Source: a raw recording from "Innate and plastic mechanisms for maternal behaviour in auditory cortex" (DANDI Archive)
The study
Mouse pups away from the nest emit ultrasonic distress calls, and virgin females can learn to retrieve them while co-housed with a mother and litter. The authors imaged calcium in excitatory or inhibitory neurons of the auditory cortex of female mice while playing pure tones, pup calls, or calls morphed to be faster or slower. The collection was made to ask how much cortical sensitivity to pup calls is innate and how experience and oxytocin shape it.

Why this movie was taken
NV36 (C57BL/6), a naive virgin at the start of co-housing, was imaged at baseline, first retrieval, +24 h and +48 h; this is the +48 h session. Prototypical calls (the most common interval between syllables) were played; sound times are not stored. One grey panel shows a calcium indicator (type not recorded) in excitatory neurons; brighter means more calcium, which rises with firing. The clip covers 0 to 59.14 s (232 frames, about 0.26 s apart), from raw frames 951-1184 of 1220. A 3-frame (0.8 s) running mean and slight smoothing blur fast events. Contrast is fixed; motion and bleaching are uncorrected. Scale is not recorded; orientation may be rotated or mirrored. The excerpt was not chosen for its content and may be uneventful.

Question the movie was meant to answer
Does the brightness of individual excitatory neurons change during the recording, and if so in which cells, when and for how long?

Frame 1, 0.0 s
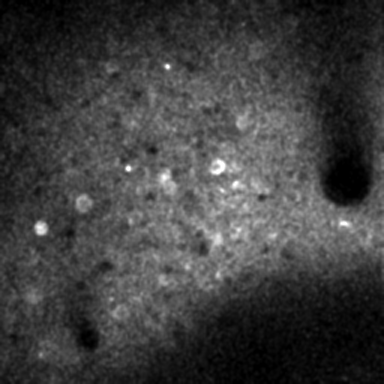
Excitatory neurons of auditory cortex, probably in the superficial layers, lie here in a dense mesh of their own dendrites and axons. Sound reaches them from the auditory thalamus and neighbouring cortical cells, while local inhibition keeps firing sparse and brief. Each burst of spikes opens voltage-gated calcium channels, so the indicator brightens quickly and then fades over about a second or more as calcium is pumped out. This female has had 48 h of co-housing with a mother and litter, and the prototypical calls test which of her neurons respond to pup distress.

At this moment most somata barely rise above the diffuse neuropil glow, as expected of sparsely active cortex. One central neuron stands out as a bright ring, its cytoplasm filled with indicator around a dim nucleus; a fainter ring and an adjoining pair of somata lie to one side. A compact soma near the margin glows throughout, either because it has just fired or because the plane misses its nucleus; indicator inside the nucleus is a third possibility. The few smallest bright points are probably processes of active cells crossing the plane. Blood vessels, which lack indicator, probably account for the large round void and the broad shadow at the tissue edge. A single frame cannot separate firing from high resting fluorescence; only subsequent change can.

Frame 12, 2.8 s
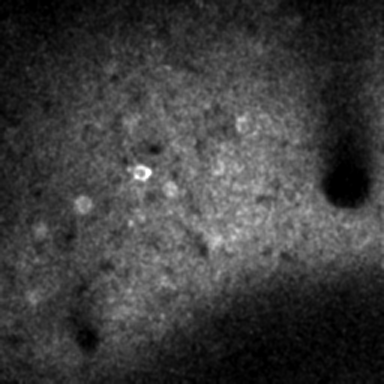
The active set of neurons turned over: cells that had recently fired cleared their calcium, then a different neuron fired. The compact marginal soma lost about half of its excess glow in roughly 1.3 s and the central ring faded more slowly, as expected when pumps remove calcium after spiking stops. One member of the adjoining pair dimmed within about a second, while its partner and the fainter ring held steady, so this was not a field-wide loss of signal. Several bright points also faded within about a second, so they were probably active processes.

Between 2.3 and 2.8 s, a previously indistinct soma to one side of the pair lit up as a bright ring, probably from a burst of spikes. Slight tissue movement at that moment could exaggerate the central ring's final drop, but hardly explains so strong an onset beside stable neighbours. Whether a call drove it is unknown.

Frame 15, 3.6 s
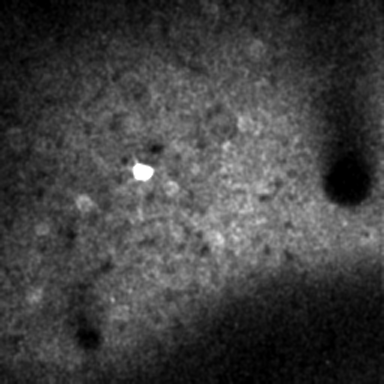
The neuron that switched on just before 2.8 s kept firing, or at least kept gaining calcium. Its cytoplasmic ring thickened by 3.1 s, and the whole soma reached the display ceiling by 3.3 s and stayed there at 3.6 s. This climb, spread over about a second, outlasts the blur expected from averaging, so a train of spikes probably added calcium faster than pumps could remove it. The clipping hides the true peak and any late decline. The filled-in nucleus may be only glare from the surrounding cytoplasm.

A thin process, probably a dendrite, now stands out from the soma, perhaps because back-propagating spikes opened calcium channels along it.

No neighbouring soma joined in: the adjacent one and the more distant ring changed little. The diffuse neuropil did, brightening by about 6% across the field from 2.6 to 3.6 s, far from this cell as well as near it. Neuropil signal pools many axons and dendrites and is often coherent over hundreds of micrometres (in visual cortex, PMC5519560), so the burst probably rode on broader input to the area. A small tissue movement just beforehand means that arousal, or a residual focus change, could also contribute.

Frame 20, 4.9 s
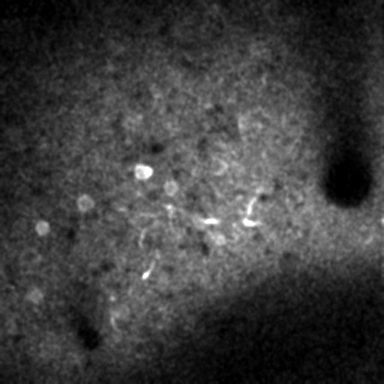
A second kind of activity has begun: thin neuronal processes have filled with calcium while the strongly firing soma starts to recover. A short segment is faintly visible by 4.1 s, and it and a nearby forked one are bright by 4.4 s. An oblique branch then brightens below them, with fainter curved strands by 4.9 s. They look like pieces of one or more branching dendritic arbors crossing the imaging plane, probably from neurons whose somata lie deeper. Dendritic spikes or back-propagating action potentials could open calcium channels along them; axons are also possible. The staggered onset may not be true propagation, since some faint rings sharpened or faded, suggesting a small focus shift that could have brought branches into view.

The firing soma stayed at the display ceiling until about 4.4 s, then dimmed enough to reveal its darker nucleus, so pumps now outpace calcium entry; this supports the glare reading. The marginal soma that was clearing its calcium during the first seconds fires again: its glow more than doubles between 4.1 and 4.9 s, while most other somata stay flat, so this is better explained by spikes than by focus.

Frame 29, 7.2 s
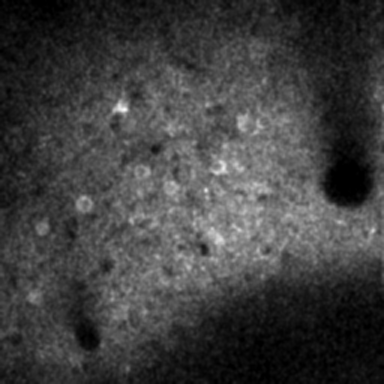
The strongly firing soma has finished its recovery while activity moved to other cells. From 5.1 s its calcium fell steadily, exposing an intact ring around a dim nucleus by 6.1 s and leaving a faint ring by 7.2 s. Pumps therefore restored near-resting calcium roughly two to three seconds after it left the display ceiling.

The branching processes cleared sooner: most faded sharply by 5.6 s, and the oblique one lingered to about 6.4 s. Thin dendrites have much membrane per volume, which speeds calcium removal, but a small focus shift around 6 s may have hastened their loss.

By 5.6 s an angular, previously silent structure had switched on, with a thin process rising from it. It is probably a pyramidal soma at its apical dendrite, or a dendritic branch point, and it stays bright at 7.2 s, suggesting continued calcium entry. A central crescent-shaped soma brightened more gradually from 6.1 s, possibly by firing, though focus could contribute. Other rings stayed visible, so recruitment remained sparse.

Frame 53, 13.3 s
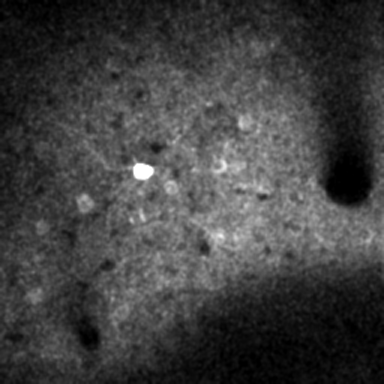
The strong soma fires again: indistinct at 12.3 s, it is a ring by 12.8 s and fills to the display ceiling by 13.3 s, about 10 s after its first burst began. Its position matches the faint ring left at 7.2 s, so it is probably the same neuron, firing after its pumps had cleared the first load. Thin processes radiate from it, probably dendrites filled by back-propagating spikes; two short segments nearby may belong to the same arbor. Neighbouring somata stay near their earlier levels, but the neuropil across the field climbs by about 6% from 11.8 s, starting before the soma. As in the first burst, this cell seems to respond far more strongly than its neighbours while many surrounding processes become active.

Before this, the central crescent gained calcium slowly and stayed a nearly complete bright ring from about 8 to 11 s, which favours sustained moderate firing; its near-disappearance at 12.3 s and partial return probably include a focus shift. The angular structure cleared by about 8.5 s. From 8.5 s a soma near the field's edge and a compact bright structure beyond it filled together, peaked near 9.3 s and cleared over two to three seconds. Two other somata on that side flickered on near 11 s, one of them beside the lateral ring. With no sound times, repeated firing cannot be tied to calls.

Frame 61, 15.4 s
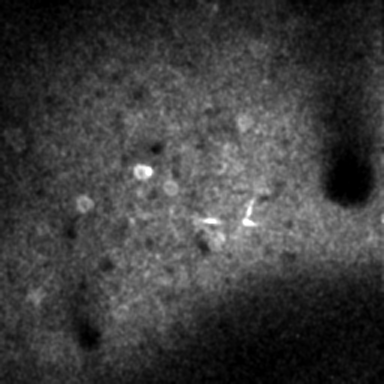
The firing soma has begun clearing its calcium while a separate set of processes fills. The soma stays at the display ceiling through 14.6 s, then dims enough by 15.1 s to uncover its darker nucleus, so pumps again outpace entry. Its thin processes and the two short segments nearby fade by about 14.1 s, well before the soma, consistent with faster clearance from small-volume dendrites. The neuropil swell that accompanied the burst also subsides.

From 14.3 s a short segment and a neighbouring forked process gain calcium, steeply between 14.6 and 15.1 s, and remain bright at 15.4 s. They occupy the places of the segment and fork of 4.4 s, so they are the same processes active again. Their parallel rise in both episodes suggests one arbor or shared input. Each time they followed the strong soma by about 1.5 s, so soma and processes repeat in the same order about 10 s apart; two repeats cannot show whether one drives the other or both follow a common input.

The central crescent fades by 14.1 s as a soma beside a small vessel becomes clearer, probably partly a focus shift. Focus alone hardly explains the processes' steep brightening beside persistent rings.

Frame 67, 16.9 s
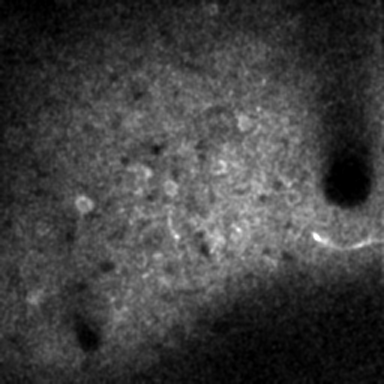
Activity has passed to a different process as the previous set clears. Beside the tissue margin, a long, smooth, unbranched neurite fills with calcium: it is a faint trace at 15.6 to 16.1 s, bright along much of its visible length by 16.4 s, and still bright at 16.9 s. It is probably a dendrite running through the plane, though an axon is possible. Its near-simultaneous brightening gives no resolvable direction of spread. The neuropil across the field rises by about 5% over the same second and a half.

The short segment and fork fade together from 15.6 s and are nearly gone by 16.4 s, strengthening the case for one arbor or shared input. The strongly firing soma drops to a faint partial ring by 16.4 s. It falls to half its clipped brightness about 1.4 s after leaving the display ceiling, just as in its first episode, so the same pumping rate accounts for both recoveries. A focus shift near 16.1 to 16.4 s is still likely, since the central crescent returns and a faint ring emerges as the tissue moves slightly. A thin curved process appearing then is therefore ambiguous, whereas the marginal neurite had begun to appear earlier.

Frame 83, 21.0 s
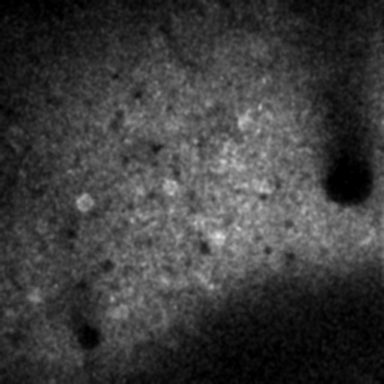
Calcium activity moves to new processes and then subsides, leaving mostly faint resting rings by 21.0 s. The marginal neurite clears first, breaking into dim pieces by 17.7 s and nearly gone by 18.9 s, again faster than a strongly loaded soma.

Meanwhile two compact points, absent at 16.9 s, are intense by 17.7 s, with a weaker third nearer the large vessel. They are probably dendrites cut across as they pass through the plane, perhaps apical dendrites of deeper pyramidal cells. The bright pair stays high to 18.9 s, shrinks by 19.7 s and is almost gone by 21.0 s; this parallel course suggests one arbor or shared input. The adjacent soma barely changes, so it is probably not their source.

Around 18.9 s a small soma beside the persistent lateral ring brightens, then is lost by 19.7 s, probably a brief burst, though focus could contribute. The central crescent blurs only at 21.0 s, when a focus shift is likely.

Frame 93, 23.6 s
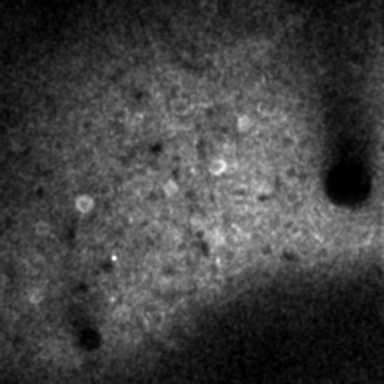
The central crescent soma appears to be firing again. Its ring returns faintly by 22.8 s, after the neuropil texture and a vessel profile shift around 22.3 s, so refocusing may account for part of its reappearance. Its stronger rise from 23.0 to 23.6 s, while the lateral ring and the soma beside it change little, is better explained by new calcium entry. The uneven ring probably reflects how the plane cuts cytoplasm around the dim nucleus.

The crescent is not alone: the neuropil across the field brightens by 7 to 8% from 22.3 to 23.6 s, starting during the largest tissue movement so far. Resting rings do not brighten with it, so focus is an incomplete explanation. A sound, or a brief body movement, could recruit many axons and dendrites together; in other mice, small body twitches occur both spontaneously and after tones, and spontaneous ones modulate a subset of auditory cortical neurons (PMC13326863). The strong soma, which fired near 3 and 13 s, stays silent this time.

Before this, a short process filled alone by 21.5 s, peaked near 21.8 s and was nearly gone by 22.8 s, probably a brief dendritic calcium transient. A beaded process beside the upper soma at 22.8 to 23.0 s could be axon or dendrite merely brought into view. A compact point, absent at 23.0 s, is intense at 23.6 s, probably another neurite crossing the plane.

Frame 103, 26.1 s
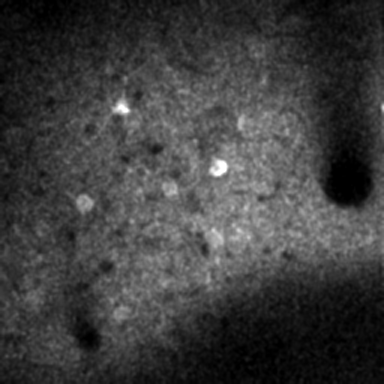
The central crescent soma keeps gaining calcium, so sustained firing is the best reading. Its cytoplasm thickens steadily from 23.6 to 24.8 s, and by 26.1 s most of the ring is near the display ceiling around a small dim nucleus. This slow climb, unlike the abrupt onsets of the other strong soma, suggests repeated moderate spiking that outpaces the pumps. The lateral soma changes from a ring to a more filled disc by 25.3 s, probably because the plane now cuts cytoplasm above or below its nucleus. That focus shift could add to the crescent's filling, but its rise began earlier.

Brief dendritic or axonal transients continue while the neuropil stays raised until about 24.6 s. The compact point is nearly gone by 24.1 s. Two short segments, one on either side of the vessel-side soma, then peak together at 24.3 to 24.6 s and fade, and an oblique neurite by the tissue margin shows at 24.8 to 25.3 s.

By 26.1 s an angular structure, barely visible at 25.9 s, fires strongly, with thin processes leaving it. Its shape and position match the one active near 5.6 s, so it is probably the same pyramidal soma or branch point.

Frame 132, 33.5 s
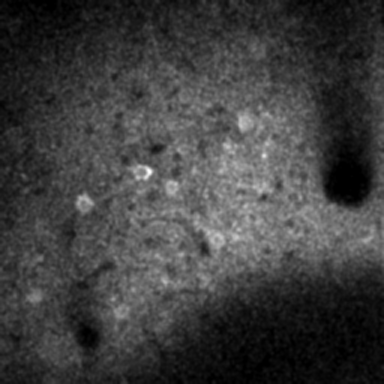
The strong soma begins its third burst after several quiet seconds. It is indistinct at 32.3 s and a bright ring by 33.5 s, with cytoplasmic calcium surrounding a dim nucleus, and its position matches the neuron that fired near 3 and 13 s. The gap since its second onset is 20.5 s, twice the first gap of 10.2 s. Its pointed, brightest side may be the base of a dendrite. Its resting neighbours change little, which favours a burst of spikes over focus.

Earlier, the angular structure and central crescent cleared. Both were still strong at 27.4 s; by 28.7 s the first was faint and the second nearly lost in the neuropil. The crescent's fall, spread over about three seconds from its peak near 26.3 s, resembles the strong soma's recoveries, and the tissue stayed still, so pumps probably removed the calcium once firing stopped.

From 29.7 s few cells were active, although the lateral ring persisted, so this was not a general signal loss. The neuropil then rose by about 6% between 31 and 32.8 s; a process at the field's edge flashed near 31.5 s, the crescent's faint ring returned, and the small soma beside the lateral ring fired weakly at 32.5 s.

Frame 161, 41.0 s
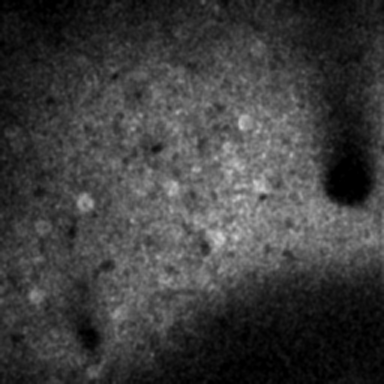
Firing passes through several neurons in turn, then subsides. The strong soma reaches the display ceiling by 34.1 s and leaves it at about 35.1 s; it is a modest ring again at 36.1 s and almost lost by 37.4 s, so its pumps cleared a large load within two to three seconds. As it recovers, the central crescent is bright by 35.6 s, and the soma beyond the lateral ring fires from 35.8 s and peaks at 36.4 s. That is the marginal soma already active at the start and near 4.9 s. The upper soma follows abruptly, peaking at 37.6 s, with a faint process below it, probably a dendrite.

The tissue jumps at 37.1 s, when the vessel-side soma fades briefly, so a focus shift probably explains the crescent's matching dip. The upper soma's peak far exceeds its earlier level, favouring spikes over focus alone.

By 38.2 s the neuropil has risen by 6 to 7% across the field. At 38.4 s an intense point, probably a neurite, appears beside the crescent, and an angular soma with a process is bright near the lower margin. All dim by 41.0 s while the lateral ring persists. Individual cells thus fire in a staggered order, some of them on a shared swell of neuropil activity.

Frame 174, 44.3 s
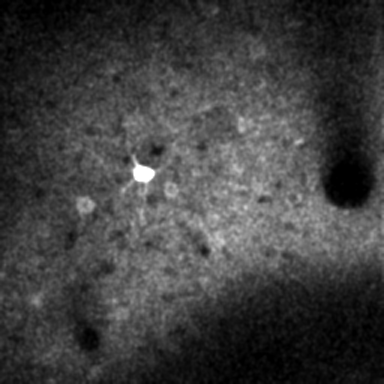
The strong soma fires its fourth burst, 10.2 s after the third began, having cleared its calcium in between. Only a faint ring at 43.3 s, it is a bright ring around a dim nucleus by 43.8 s and clipped throughout by 44.0 s. So rapid a climb suggests a high-frequency burst of spikes; the filled nucleus may again be glare. A stout process and several thinner ones now stand out from the soma, probably dendrites loaded by back-propagating spikes.

The adjacent soma stays a weak ring, the lateral ring barely changes and the central crescent is invisible, so the burst did not recruit these neighbours. The neuropil nevertheless climbs by about 6% across the field between 42.5 and 44.3 s, as it did around the first two bursts. The upper and vessel-side somata weaken by 44.3 s, when the tissue jumps slightly; a focus shift cannot explain the burst, which began earlier.

Beforehand, neurites showed brief transients: a point near the field's centre at 42.0 to 42.5 s, with a short streak at 42.0 s, then one nearer the large vessel at 43.3 to 43.8 s, fading by 44.3 s.

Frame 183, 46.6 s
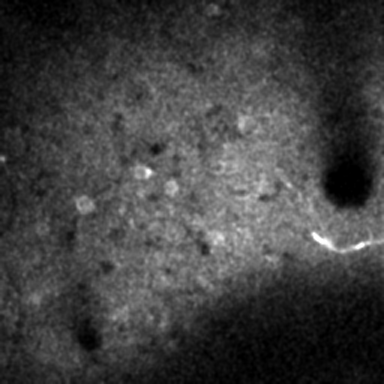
The strongly firing neuron recovers while a neurite near the large vessel fills with calcium. The soma stays clipped through 45.1 s, then dims to uncover its nucleus by 45.8 s, so pumps outpace entry once the burst wanes. By 46.6 s only its pointed side remains bright, as at 33.5 s. That side may be a dendrite base, or thicker cytoplasm beside the nucleus. Its thin dendrites had faded by 45.1 s, clearing before the soma again.

A process below the adjacent soma and a few short segments brighten at 45.1 s and fade within about a second, probably brief dendritic transients. The process lies where a strand lit up near 5.1 s, also about two seconds after the strong soma's onset.

The neurite between the large vessel and the tissue margin is the one that filled at 16.4 s, active again about 30 s later. Both its ends are visible by 46.1 s, the outer one brighter, and the whole bent stretch is intense by 46.3 s. Averaging blurs so short a lag, so no direction of spread can be claimed. The tissue is steady and the central crescent is only beginning to reappear, which favours calcium entry over focus.

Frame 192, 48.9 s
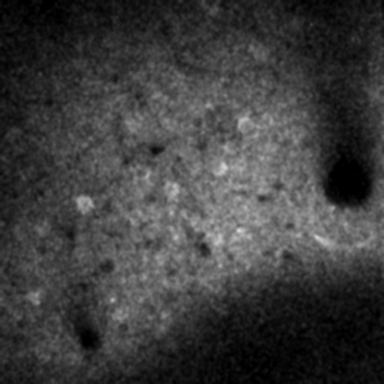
The central crescent soma fires briefly while the bent neurite clears its calcium. Invisible from about 41 to 46 s and barely distinct at 46.6 s, the crescent is a clear ring by 47.1 s and brightest at 47.4 to 47.6 s, its cytoplasm surrounding a dim nucleus; it weakens from 48.1 s, leaving a partial glow by 48.9 s. Neighbouring somata change much less, so a short burst of spikes is more likely than focus alone, though this cell has gone in and out of focus before.

The neurite dims progressively from 47.1 s and is a faint trace by 48.9 s. Its thicker inner stretch outlasts the thin outer one, as expected if less membrane per volume slows calcium removal, although a small focus shift could expose them unequally. The strong soma's bright side shrinks to a spot and is nearly lost by 48.1 s, completing its recovery.

A point beside the vessel-side soma flashes at 47.6 to 48.1 s, probably a crossing neurite. The lateral ring persists, so activity is subsiding without a general signal loss.

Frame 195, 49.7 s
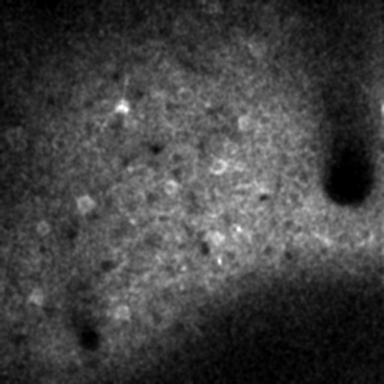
An angular neuron starts a strong calcium transient as a wider swell of activity begins. It is absent at 49.2 s, a faint patch at 49.4 s and close to the display ceiling by 49.7 s, with one thin process rising from it and a fainter one slanting away below. It is probably a pyramidal soma at the base of its dendrites, or a branch point, loaded by a burst of spikes. Its shape and position match the structure active near 5.6 and 26.1 s, so this is probably a third episode in the same cell.

The neuropil brightens across the field by about 6% between 48.9 and 49.7 s, and several resting somata sharpen into thin rings as its texture crispens. The tissue moved slightly just before, so a small focus shift explains the sharpening, but the neuropil rise may also report many axons and dendrites becoming active together; the movie cannot separate these fully. A short streak below the vessel-side soma brightens by 49.4 s, probably a neurite transient; a nearby point brightening at 49.7 s is less certain. The bent neurite continues to clear.

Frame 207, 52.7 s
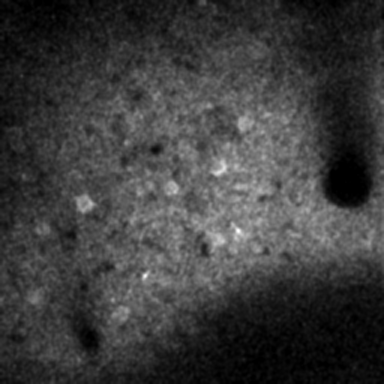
The angular neuron, two neurite segments and the central crescent brighten almost together, then subside. Besides the angular cell, which peaks at 50.2 s and is faint by 51.7 s, several processes start within about half a second of 49.7 s, and the neuropil stays raised across the field until about 52 s before falling back by 52.7 s. This is the closest the movie comes to a population event, and it suggests a shared input or arousal change. The angular cell clears faster than the strong soma did, which leans toward a dendrite base or branch point, though a focus change could hasten its loss.

The central crescent gains calcium from 49.7 s, is strongest from about 50.7 to 52.0 s and has clearly dimmed by 52.7 s, so it probably fired. The marginal soma beyond the lateral ring responds briefly, peaking near 51.2 s, and the small soma beside the ring more weakly near 51.5 s.

The uncertain point of 49.7 s is a real neurite transient: by 50.2 s it is a thick, intense segment that decays slowly to a spot at 52.7 s. A second segment beside the small vessel fills with it and clears by about 51.7 s. The same two segments brightened together near 24.5 s, so they probably share an arbor or an input and differ in calcium removal. The sound times needed to test a common drive are missing.

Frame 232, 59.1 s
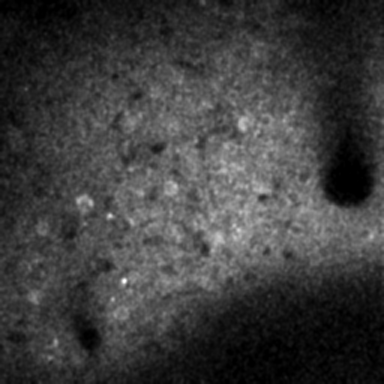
Most neurons end the clip near resting calcium, apart from modest late responses in the central crescent and a few brief neurite transients. The neuropil swells by about 6% from 53.0 to 54.3 s; the crescent's ring clears up with it, dips by 55 s and is strongest near 56.1 s. The neighbouring soma changes little, so the crescent probably fired a few more spikes. It weakens by 57.1 s, breaks into faint patches by 58.1 s and is lost by 59.1 s. Calcium removal explains the early decline, but such complete loss, with altered neuropil texture, suggests it also left focus.

The thick segment of 52.7 s has largely cleared by 53.8 s, when a streak below the vessel-side soma appears, in the place of the one seen at 49.4 s; this lasts to 54.8 s and is gone by 55.8 s. The strong soma does not fire again. At 59.1 s two compact points, absent a second earlier, are bright, probably neurites crossing the plane, although refocusing could contribute. The lateral ring and upper soma persist, so somatic activity remained sparse to the end, and without sound times its link to calls stays untested.

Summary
Excitatory neurons in auditory cortex receive thalamic and local input, but inhibition usually keeps their firing sparse. Spikes admit calcium and brighten the indicator; pumps then restore rest. Here strong activity passed among a few somata and many neurites, while the neuropil, which pools axons and dendrites, swelled repeatedly by about 3 to 9% across the whole field. Resting somata did not brighten with these swells, but they tended to follow small tissue movements by about a second, so sound, arousal and residual focus changes all remain possible causes.

The strongest soma, lying between the lateral ring and central crescent, fired four times, from about 2.8, 13.1, 33.5 and 43.8 s, in one fixed position and with similar recoveries. The central crescent rose more gradually, around 8 to 11, 23 to 28, 35 to 39, 47.5, 50 to 53 and 56 s. An angular soma or dendritic branch point fired near 5.6, 26 and 50 s. A marginal soma was bright at the start and again near 4.9, 36.4 and 51.2 s. Neurites had brief transients and several recurred, including a long bent one at 16.5 and 46.5 s. The lateral ring and upper soma persisted to 59.1 s, so the quieter ending was not general signal loss.

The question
Yes: individual excitatory neurons change brightness, and the movie answers clearly for the strongest soma and partly for the others. Each of its episodes lasts about 2.4 to 3 s above half of its clipped peak and four to five seconds in all; between them it is indistinct, as at 23.6 and 59.1 s. The crescent changes over one to several seconds, with focus shifts contributing. The angular cell and marginal soma are bright for about one to three seconds each time. The small soma beside the lateral ring (11, 19, 32.5 and 51.5 s), the upper soma (37.6 s), one near the field's edge (9.2 s) and one near the lower margin (38.4 s) also fire. Most other visible somata change little. Clipping hides true peaks, averaging blurs onsets, and missing sound times leave responses to calls untested.

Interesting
1. The strongest soma's onsets are 10.2, 20.5 and 10.2 s apart, multiples of one interval to within a frame, closer than four random times would usually fall. The neuropil also swells at the first five of these regular times, including 23.6 s when the soma is silent, and weakly near 54 s. A regular stimulus with failed somatic responses would explain this; a slow intrinsic or movement rhythm could too. Most other recurring cells do not keep this interval. Confidence is moderate in the regularity, low in its cause. In mice trained on a complex sound, about 5% of superficial auditory neurons burst reliably to it (PMC7459331), so such a cell is plausible here. Recordings with sound times, silent trials and a camera on the animal would decide.

2. Neurites brighten without an obvious firing soma; the bent neurite at 16.5 and 46.5 s is clearest, and two short segments beside the vessel-side soma fill together at 24.5 and 50.5 s. They could be dendrites or axons of cells outside the plane, or show local dendritic spikes. I am fairly sure the calcium rises are real, but not of their source. Fast volumetric imaging of sparsely labelled cells would trace them.

3. The strongest soma rises to the display ceiling within about a second, whereas the crescent takes up to four seconds, suggesting different firing patterns or calcium handling. Confidence is moderate for the contrast but low for its cause, given focus shifts. Simultaneous cell-attached recording and motion-corrected imaging would relate spikes to calcium in each cell.

